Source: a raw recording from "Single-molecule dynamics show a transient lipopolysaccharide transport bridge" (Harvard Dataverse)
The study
The authors follow single dye-labelled subunits (LptA, B, C, D or E) of the machine that carries lipopolysaccharide from the inner to the outer membrane, in bacteria inferred to be live Escherichia coli.

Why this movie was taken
It is one of many recordings comparing subunit motion with and without altered Lpt proteins. These cells carry an arabinose-inducible LptC-LptA fusion; this is an uninduced control, with no arabinose and no stimulus during filming. Yellow to white: labelled LptB, the cytoplasmic ATPase of the inner-membrane complex (identity inferred from strain numbers; tag and dye unknown). Blue: cell bodies from one inverted phase-contrast still taken about 34 s earlier, repeated in every frame, so it cannot show change and may be offset. TIRF lights only the cell side next to the coverslip. 150 frames, 0.10 s apart, 0 to 15.2 s of a 41 s recording; spot-rich 30.7 µm crop, 0.080 µm per pixel, smoothed, static background subtracted, fixed contrast with brightest objects saturated, no bleach or drift correction. Spots may vanish by bleaching, blinking or leaving the lit zone; some may be dye on the glass. Brightness and spot counts are not comparable between movies.

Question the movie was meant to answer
Without induction of the fusion, how do labelled LptB spots behave over time: do they move, stay in place, appear or disappear, and where relative to the cell bodies?

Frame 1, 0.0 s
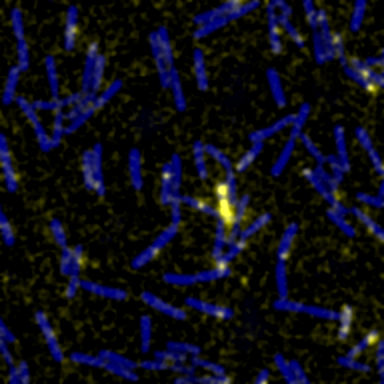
These rod-shaped bacteria, inferred to be E. coli, export lipopolysaccharide (LPS) through the Lpt machine. In known models, a dimer of the ATPase LptB sits on the cytoplasmic face of the inner membrane beneath LptF and LptG, and its ATP hydrolysis drives LPS out of the membrane and onto LptC. LptA then links LptC to LptD-LptE in the outer membrane, forming a protein bridge across the periplasm. Labelled LptB therefore reports on the inner-membrane end. An LptB2FGC complex outside a bridge should diffuse in the fluid membrane, whereas one joined to the far less mobile outer-membrane complex should be held nearly still. With the LptC-LptA fusion uninduced, this control should show mainly the motion set by the cells' native Lpt proteins.

At the start, detectable LptB is sparse and uneven: many cells show little signal above background, while others carry one or a few compact spots along their length or near an end, each probably one or a few labelled molecules. One cell in the central cluster is saturated along much of its length, perhaps from unusually heavy labelling or a damaged cell that took up dye. A few spots lie off any cell body and may be dye on the glass or offset from the earlier still. One frame cannot separate tethered from diffusing LptB.

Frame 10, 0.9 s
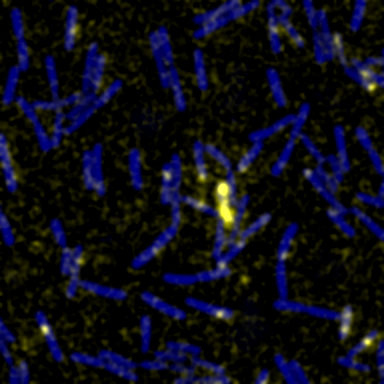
Much of the bright LptB is confined over this first second, as expected if inner-membrane complexes are held by bridges to the outer membrane. Spots near the end of the short cell below the central cluster, midway along its bent neighbour and in the cells left of the saturated one keep nearly the same positions while their brightness flickers. A freely diffusing inner-membrane complex could probably wander about half a micrometre in this time. Still, the off-cell spot below the cluster is just as stationary, so immobility alone does not prove a bridge.

Some LptB behaves differently. Near the lower right edge, a spot holds until about 0.4 s, then shifts roughly 0.4 µm along its cell, perhaps an unbridged complex diffusing or one just released. A spot emerges in the lower-left cell by 0.4 s, and another at a cell end beside the saturated cell by 0.8 s; diffusion into the lit zone or dye blinking could explain both, without new synthesis or assembly.

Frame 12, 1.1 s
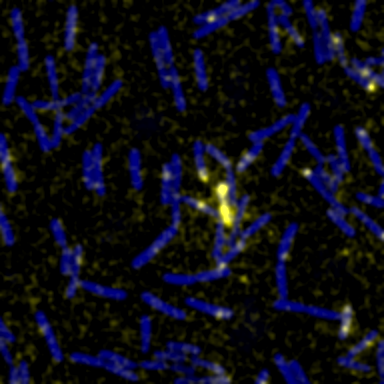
LptB in the lower-left cell, a bright spot at 0.9 s, is undetectable at 1.0 s and only a faint trace near its old position at 1.1 s. A dye bleaching or blinking off would look like this, but so would a complex moving around the curved cell out of the lit zone or blurring as it travels. The spot had already shifted about 0.3 µm just before it faded, whereas LptB held in the bent cell, the short cell below the cluster and the cell reaching the saturated one has stayed lit in every frame. Movement is therefore at least as likely as dye loss. Neither shows that LptB left its complex or that a bridge came apart. The LptB that had moved near the lower right edge dims by about half over two frames while staying within about 0.2 µm.

In the paired cells at the top edge, a spot strengthens at 1.0 s and is compact by 1.1 s, perhaps as LptB enters the lit zone or its dye recovers. LptB midway along the bent cell and beside the saturated cell stays put, still consistent with bridge tethering.

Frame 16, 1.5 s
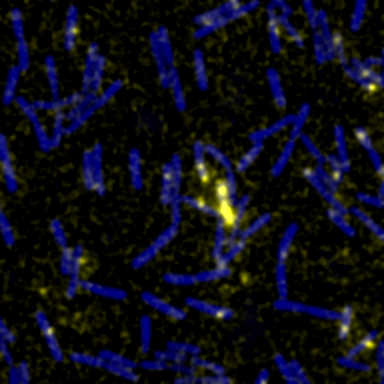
LptB in the lower-left cell is detectable again at 1.2 s and then travels about 0.5 µm along the cell by 1.5 s, as expected of an inner-membrane complex diffusing without a bridge to hold it. Its absence around 1.0 s therefore probably reflects LptB leaving the lit zone or blurring as it moved, although a blink or a second molecule remains possible. Near the lower right edge, LptB brightens again by 1.4 s close to where it dimmed, so it had not been lost.

In the cell just above and left of the saturated one, LptB stays at the cell end while a second spot emerges at 1.4 s about 1 µm along the cell and persists. Because the first remains, the second is another molecule becoming visible. LptB in the paired cells at the top edge weakens from 1.2 s. Signal appears more than 2 µm farther along that pair from 1.4 s, too far to be the same molecule in that time.

LptB in the bent cell and the short cell below the cluster still holds position, extending its confinement to about 1.5 s. Held and travelling LptB thus coexist in this field.

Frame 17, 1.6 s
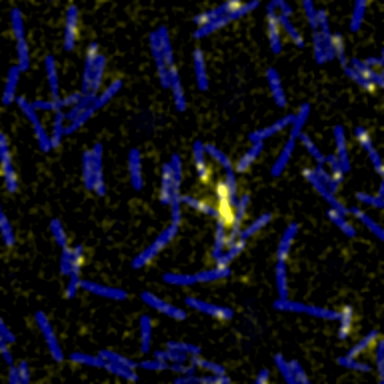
LptB in the lower-left cell disappears again within one frame, about 0.4 s after returning, with no replacement spot elsewhere along the cell. Because it had been travelling along the cell, passage out of the lit zone explains the loss as well as a dye blinking or bleaching does, and neither means a bridge came apart. Near the lower right edge LptB also shifts about 0.25 µm and dims by half, as a diffusing complex would if it moved away from the coverslip. The off-cell spot below the central cluster dips by only about a quarter, the ordinary flicker of an immobile dye.

In the small group of cells above the lower-left cell, LptB at one cell's edge becomes brighter and more compact, within about 0.2 µm of its fainter signal at 1.5 s. This is probably the same molecule flickering, rather than new complexes gathering. Two sites in the paired cells at the top edge also brighten.

LptB in the bent cell and beside the saturated cell still holds position. One frame is too short to follow diffusion far, so the still sites remain the clearest signal of tethering.

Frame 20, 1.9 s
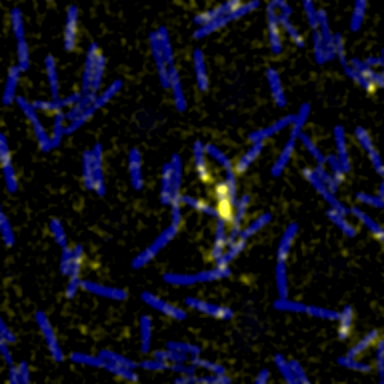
LptB divides between complexes that stay put and a few that shift noticeably within 0.3 s, as expected if only some are bridged to the outer membrane. Near the upper end of a cell at the right edge, LptB bright at 1.6 s moves about 0.3 µm by 1.8 s, dimming between, and is lost at 1.9 s. In the right-hand cell group, LptB shifts a similar distance along its cell. Unbridged diffusion explains these changes better than a blinking dye on a fixed complex.

In the saturated cell, strong signal reached the lower end through 1.7 s, then fell at 1.8 s and stayed low, while the rest remained saturated. One bright emitter there may have bleached or blinked, or labelled protein may have left the lit zone. Saturation hides any movement toward the middle. The cell-edge spot above the lower-left cell dims from 1.7 s, so its earlier brightening was transient.

The two LptB sites in the cell above and left of the saturated one persist about 1 µm apart, and LptB in the bent cell stays put to 1.9 s, compatible with bridge tethering without proving it.

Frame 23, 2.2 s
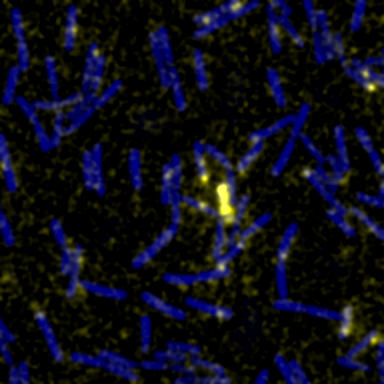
Two LptB behaviours now sit side by side in one cell. In the cell above and left of the saturated one, LptB at the cell end stays fixed, while the second spot fades and moves about 0.5 µm farther from it by 2.2 s. A bridge could hold the first, whereas the second behaves like a complex diffusing in the inner membrane. In the right-hand group, LptB likewise continues along its cell by about 0.4 µm, dimming as it goes.

In the lower-left cell, LptB becomes detectable at one end at 2.1 s and stays close to it at 2.2 s, after no clear spot at 1.9 or 2.0 s. No track leads to it, so a complex entering the lit zone or a dye recovering is more likely than new bridge assembly.

In the saturated cell, signal returns toward the lower end at 2.0 s and is weaker there by 2.2 s. This makes permanent bleaching an incomplete explanation for the earlier loss; blinking or moving labelled protein fits better, though saturation prevents tracking. LptB in the bent cell and in the short cell below the cluster stays put, so confinement there now spans 2.2 s.

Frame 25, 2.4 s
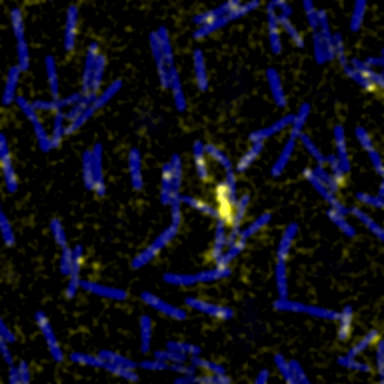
Held and roaming LptB remain distinguishable. In the cell above and left of the saturated one, LptB at the cell end dims to 2.4 s while the spot more than 1 µm along the cell becomes compact and bright. This could pass for a hop, but both spots are visible at 2.3 s, so two molecules are present: one fixed at the end, the other the wandering complex.

The lower-left cell shows LptB on the move. It sits near the cell tip at 2.2 s, is faint there at 2.3 s, and lies about 0.5 µm inward at 2.4 s. An unbridged complex diffusing in the inner membrane is the simplest reading, and the dim frame fits blur during movement, though a second molecule appearing cannot be excluded.

In the paired cells left of the saturated one, LptB holds its site. LptB in the bent cell and the short cell below the cluster stays put to 2.4 s, which remains compatible with bridge tethering.

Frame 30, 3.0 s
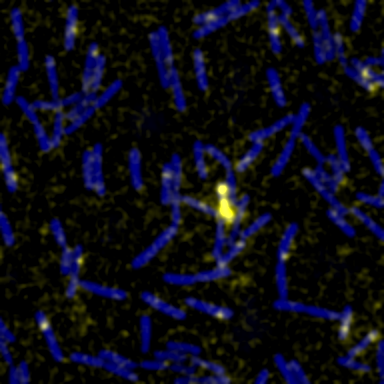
LptB in the lower-left cell keeps travelling inward, favouring a roaming inner-membrane complex over one held at a site. It moves another 0.3 µm from the tip between 2.4 and 2.6 s, is too faint to place from 2.7 to 2.9 s, and is bright again at 3.0 s close to its 2.6 s position. The faint spell may be motion blur, an excursion out of the lit zone or a blink.

The cell above and left of the saturated one separates two kinds of loss. LptB fixed at the cell end goes dark between 2.4 and 2.6 s without shifting, as when a single dye bleaches. The wandering LptB instead travels back almost 1 µm toward that end by 2.9 s and then fades. In the right-hand cell group, LptB is compact at 2.6 to 2.7 s, wanders a few tenths of a micrometre and dims by 3.0 s. In the cell reaching the saturated one, LptB stays put but falls to about half brightness at 3.0 s.

LptB midway along the bent cell and in the short cell below the cluster remains confined to 3.0 s, as bridge tethering predicts.

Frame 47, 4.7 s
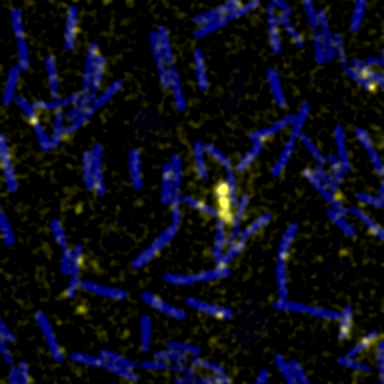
Some LptB clearly diffuses along its cell while other LptB does not move at all. In the paired cells at the top edge, one spot creeps along the cell from 3.0 s and lies about 1.1 µm farther on by 3.8 to 4.5 s, with a brief faint gap. In the lower-left cell, LptB continues about 0.6 µm along the cell to 3.7 s and is then lost. In the slanting cell at the right edge, LptB covers 0.5 µm between 3.7 and 4.0 s. These are the motions expected of inner-membrane complexes without a bridge, and their losses need no bleaching if they pass around the cell out of the lit zone.

In the cell reaching the saturated one, the dip at 3.0 s lasts a single frame, and LptB then holds its site and level. LptB in the bent cell and the short cell below the cluster remains confined to 4.7 s. LptB also becomes visible in the triangular cell group by 3.9 s and stays within about 0.3 µm.

Off-cell spots are just as still: one near the lower-left cell appears at 3.9 s, and the one below the cluster vanishes in a step near 4.6 s. Dye on glass could thus mimic tethering.

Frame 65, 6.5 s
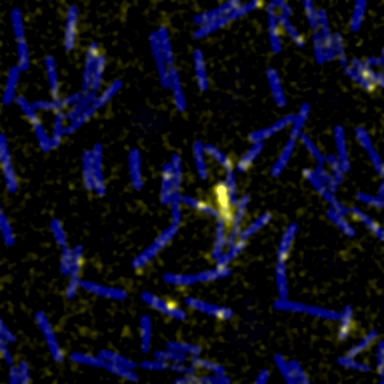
Roaming LptB again stands apart from anchored LptB. In the paired cells at the top edge, a spot travels about 1 µm back along the cell between 5.0 and 5.9 s, probably the molecule seen earlier. In the slanting cell at the right edge, LptB covers about 1 µm in only 0.3 s near 5.6 s. The lower-left cell shows LptB again from 5.1 s, drifting about 0.6 µm by 6.0 s. Such travel means these complexes are not held by a bridge at those moments.

In the triangular cell group, LptB stays near its site to 5.2 s, fades by 5.3 s and is bright there again at 6.3 s, so the loss was temporary. The off-cell spot near the lower-left cell also drops at 5.3 s and returns only weakly, so a stuck dye can dim without any bridge coming apart.

In the short cell just left of the one below the cluster, a spot lights up between 6.4 and 6.5 s with no track leading to it. LptB in the cell reaching the saturated one, the bent cell and the short cell below the cluster stays confined to 6.5 s, strengthening the case for stable anchoring, probably by bridges, though immobilised dye remains possible.

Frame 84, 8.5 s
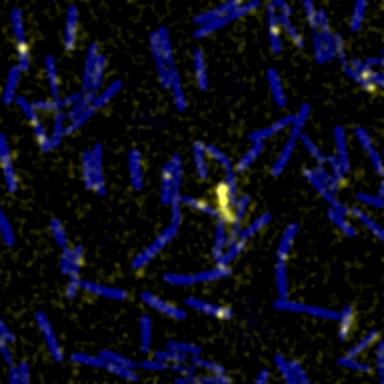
LptB in the short cell just left of the one below the cluster is held and dims in a step. Its bright spot stays within about 0.1 to 0.2 µm from 6.5 to 8.0 s, then falls within about 0.2 s to roughly a third to a half of its level and remains at the same point to 8.5 s. At least two dyes on one anchored object explain this best: two labels in an LptB dimer, neighbouring complexes, or labelled material stuck at the cell's edge. A small group above the cell's outline shows a simpler ending: LptB at the upper end of the bundle above the triangular group, lit since 1.6 s, disappears in one frame near 8.2 s, as a single dye would when it bleaches. The off-cell spot near the lower-left cell brightens again from about 7.5 s and is gone by 8.5 s, so dye on glass can mimic such episodes.

In the upper-left cell, LptB is visible from 7.5 s at a fixed site, dims at 8.2 s and is bright at 8.5 s roughly 0.4 µm farther along. A held complex that starts to move, or a second molecule, could explain that shift. LptB in the cell reaching the saturated one, the bent cell and the short cell below the cluster remains confined to 8.5 s.

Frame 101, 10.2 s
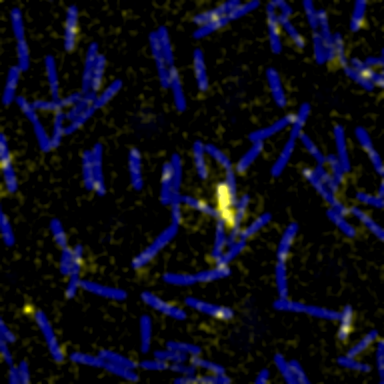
LptB in the upper-left cell, after holding one site, now moves on along the cell. From its 8.5 s position it is barely detectable at 8.8 s, then is bright from 9.0 s another 0.4 to 0.5 µm farther in the same direction, where it wanders within about 0.4 µm to 9.9 s before it is gone at 10.2 s. The total shift of 0.8 µm or more suggests a complex that was held, moved and lingered again, as intermittent tethering would allow, although a second molecule cannot be excluded.

Two long-held LptB sites end differently, without moving. The brightest spot in the group near the upper right edge weakens from 8.6 s and is gone at 9.1 s, while one in the lower part of the central cluster vanishes in one frame near 10.0 s. Both had been lit since the start, so bleaching is the best explanation. LptB in the cell reaching the saturated one and in the bent cell holds position to 10.2 s.

In the saturated cell, the lower-end signal rises by 9.4 s, falls at 9.9 s and returns at 10.2 s, so permanent bleaching cannot account for these drops. Beyond the lower-left cell's upper end, an off-cell spot appears at 9.6 s and stays put, probably dye on glass.

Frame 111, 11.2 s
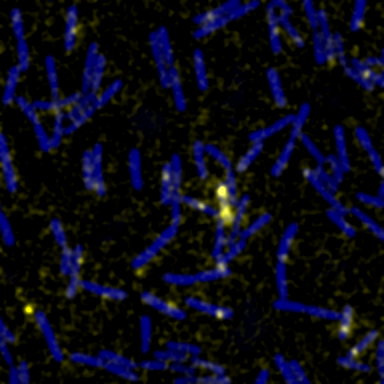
LptB in the saturated cell loses much of its signal over about a second, enough to show that it is not one uniform sheet. The signal, continuous along the cell at 10.2 s, thins in the middle within about 0.3 s and by 10.7 s is a compact patch toward the upper end and a broader, more variable one roughly 1.5 to 2 µm below. The lower patch is weaker at 11.2 s. Several dyes bleaching or blinking could explain this dimming, and labelled protein moving along the cell or out of the lit zone could too. The remaining patches may be clusters of labelled LptB or abnormal accumulations in a damaged cell; saturation had hidden them.

In the short cell just left of the one below the cluster, the reduced signal persists at exactly the site that was bright at 8.0 s, so that object is still anchored with fewer emitting dyes. In the lower-left cell, LptB shows only from about 10.6 to 10.9 s, close to the cell's end. LptB in the cell reaching the saturated one, the bent cell and the short cell below the cluster stays confined, compatible with bridge tethering. The equally still off-cell spot by the lower-left cell keeps adsorbed dye a live alternative.

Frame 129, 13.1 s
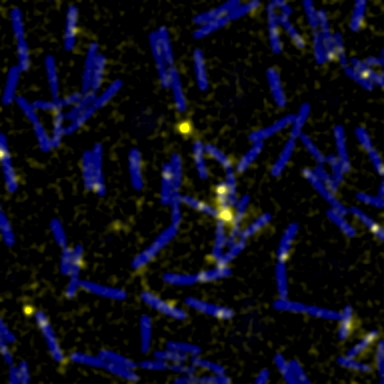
A long-held LptB starts to move. In the short upright cell between the bent cell and the lower right edge, LptB that had kept its site since the start shifts about 0.5 µm along the cell between 12.8 and 13.1 s. Release from an anchor, perhaps a bridge, would look like this, though the cell itself could have pivoted unseen. In the cell extending right from the small group above the lower-left cell, LptB becomes visible by 11.8 s, travels about 0.7 µm by 12.6 s and is then lost. In the upper-right bundle, by contrast, LptB appears by 11.8 s and stays fixed to 13.1 s, as bridge tethering predicts.

The saturated cell regains signal by 11.5 s, including a middle patch, and settles into two patches about 1.5 to 2 µm apart. The middle signal fades again by 11.9 s. The earlier dimming was therefore largely reversible, so blinking or protein moving along the cell and in and out of the lit zone matters more than bleaching.

A very bright spot absent at 12.8 s appears at 13.1 s over 1 µm beyond the upper-central cells, probably dye or labelled debris landing on glass.

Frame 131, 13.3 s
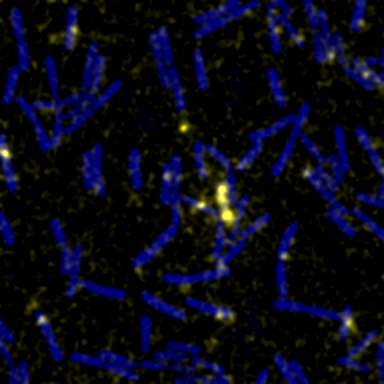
LptB in the short upright cell between the bent cell and the lower right edge moves a further 0.2 µm by 13.3 s, continuing its departure from the site it had long held. Loss of an anchor, perhaps a bridge, is one explanation; a pivoting cell is another.

Elsewhere LptB goes dark within single frames. At the cell edge in the small group above the lower-left cell, a signal lit since the start vanishes between 13.1 and 13.2 s, and in the short cell left of the one below the cluster the remaining signal drops at 13.3 s. Both had been still until then, so bleaching or blinking explains them better than bridges coming apart. LptB in the curved cell under the central cluster is also undetected at 13.3 s, and LptB near the lower right edge, a cell where it roams, fades at 13.2 s and is gone at 13.3 s, perhaps by leaving the lit zone.

The off-cell spot beyond the lower-left cell's upper end collapses within 0.1 to 0.2 s, and the one beyond the upper-central cells dims in place; neither needs Lpt machinery. In the saturated cell, signal fills in between its two patches by 13.3 s. LptB in the bent cell stays confined.

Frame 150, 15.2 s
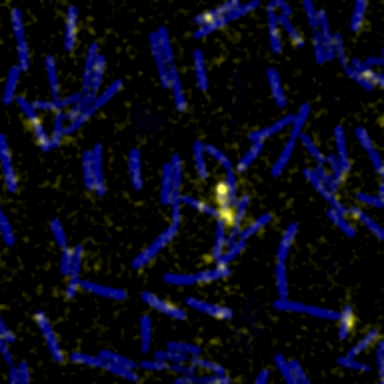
Several LptB molecules held since the start go dark in place. In the bent cell the signal ends in a step between 13.7 and 13.9 s and has not recovered at 15.2 s; LptB at an end of the right-hand cell group is lost by 13.8 s, and LptB in the paired cells left of the saturated one near 14.0 s. Each was steadily lit for more than 13 s, so a last dye bleaching is the best explanation, and the complexes may still be anchored there. The spot beyond the upper-central cells vanishes by 13.4 s, showing that dye on glass can end the same way.

In the short upright cell between the bent cell and the lower right edge, LptB stays at its new position from 13.3 to 15.2 s, so it moved once and stopped, as a complex released and held again could do. In the left arm of the triangular group, LptB lights up by 13.9 s, and a second site nearly 2 µm along the cell by 14.1 s. Both are visible at 15.2 s, so they are separate molecules. LptB in the cell reaching the saturated one holds position.

Over these 15 s, some LptB is fixed and some travels along its cell, as a mixture of bridged and unbridged complexes would, although the motionless off-cell spots keep that inference tentative.

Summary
In known models, an LptB dimer powers LPS extraction beneath LptFG at the inner membrane, and LptC, LptA and LptDE carry the LPS across to the outer membrane. A bridged complex should therefore take on the outer membrane's low mobility, as the inner-membrane protein TolA does when a colicin links it to the outer membrane (PMC5852019).

Over 15.2 s, LptB showed two behaviours. Some was fixed: in the short cell below the central cluster and the cell reaching the saturated one it held position throughout, and in the bent cell until about 13.7 s. Fixed on-cell spots scattered no more than dye on the glass, were steadily lit and often ended in one step, as when a dye bleaches. Other LptB travelled along its cell: about 0.5 µm from 1.2 to 1.5 s in the lower-left cell, 1 µm from 5.0 to 5.9 s in the top-edge pair, and 1 µm in 0.3 s near 5.6 s at the right edge. The saturated cell dimmed into patches at 10.7 to 11.2 s and partly recovered by 11.5 s.

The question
Without induction, LptB spots both stay and move. Of 73 tracks lasting about 1 s or more, 26 were still, 35 clearly mobile and 12 intermediate. Still tracks lasted longer and made up about 70% of the tracked time. Pooled mobile LptB spread at roughly 0.06 µm²/s as seen in projection. All mobile tracks lay on cell bodies, as did 22 of 26 still ones, although cells cover only a quarter of the field. Mobile spots came and went repeatedly, as in the lower-left cell, probably more by leaving the lit zone or blurring than by blinking, since fixed on-cell spots rarely dimmed.

The movie does not show that bridges cause the stillness: off-cell spots, such as the one near the lower-left cell at 10.2 s, were equally still. Fast LptB may blur into background, so the mobile fraction is probably underestimated. The effect of the fusion needs a proper induced comparison.

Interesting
1. LptB in the short upright cell between the bent cell and the lower right edge held one site for almost 13 s, moved about 0.7 µm between 12.8 and 13.3 s, and stayed at its new position to 15.2 s. It may have lost one bridge and joined another. Confidence is low to moderate, because a single event could also be a pivoting cell. Filming cell outlines with LptB, with and without LptD depletion, would test this.

2. In the short cell left of the one below the cluster, a fixed signal lit up at about 6.5 s, fell to less than half near 8.1 s and dropped again at 13.3 s. Two or more dyes on one object would do this, as in a doubly labelled LptB dimer or a cluster of complexes. Confidence is low, since it switched on abruptly at the cell's edge, as material landing on glass would. Counting bleaching steps and co-imaging labelled LptD would help.

3. The saturated cell's signal breaks into patches and refills within about a second. Labelled protein may move within a damaged or overlabelled cell, or many dyes may be blinking. That the signal is unusual is clear, but the cause is uncertain. A membrane-integrity dye and photobleaching recovery of one patch would help.

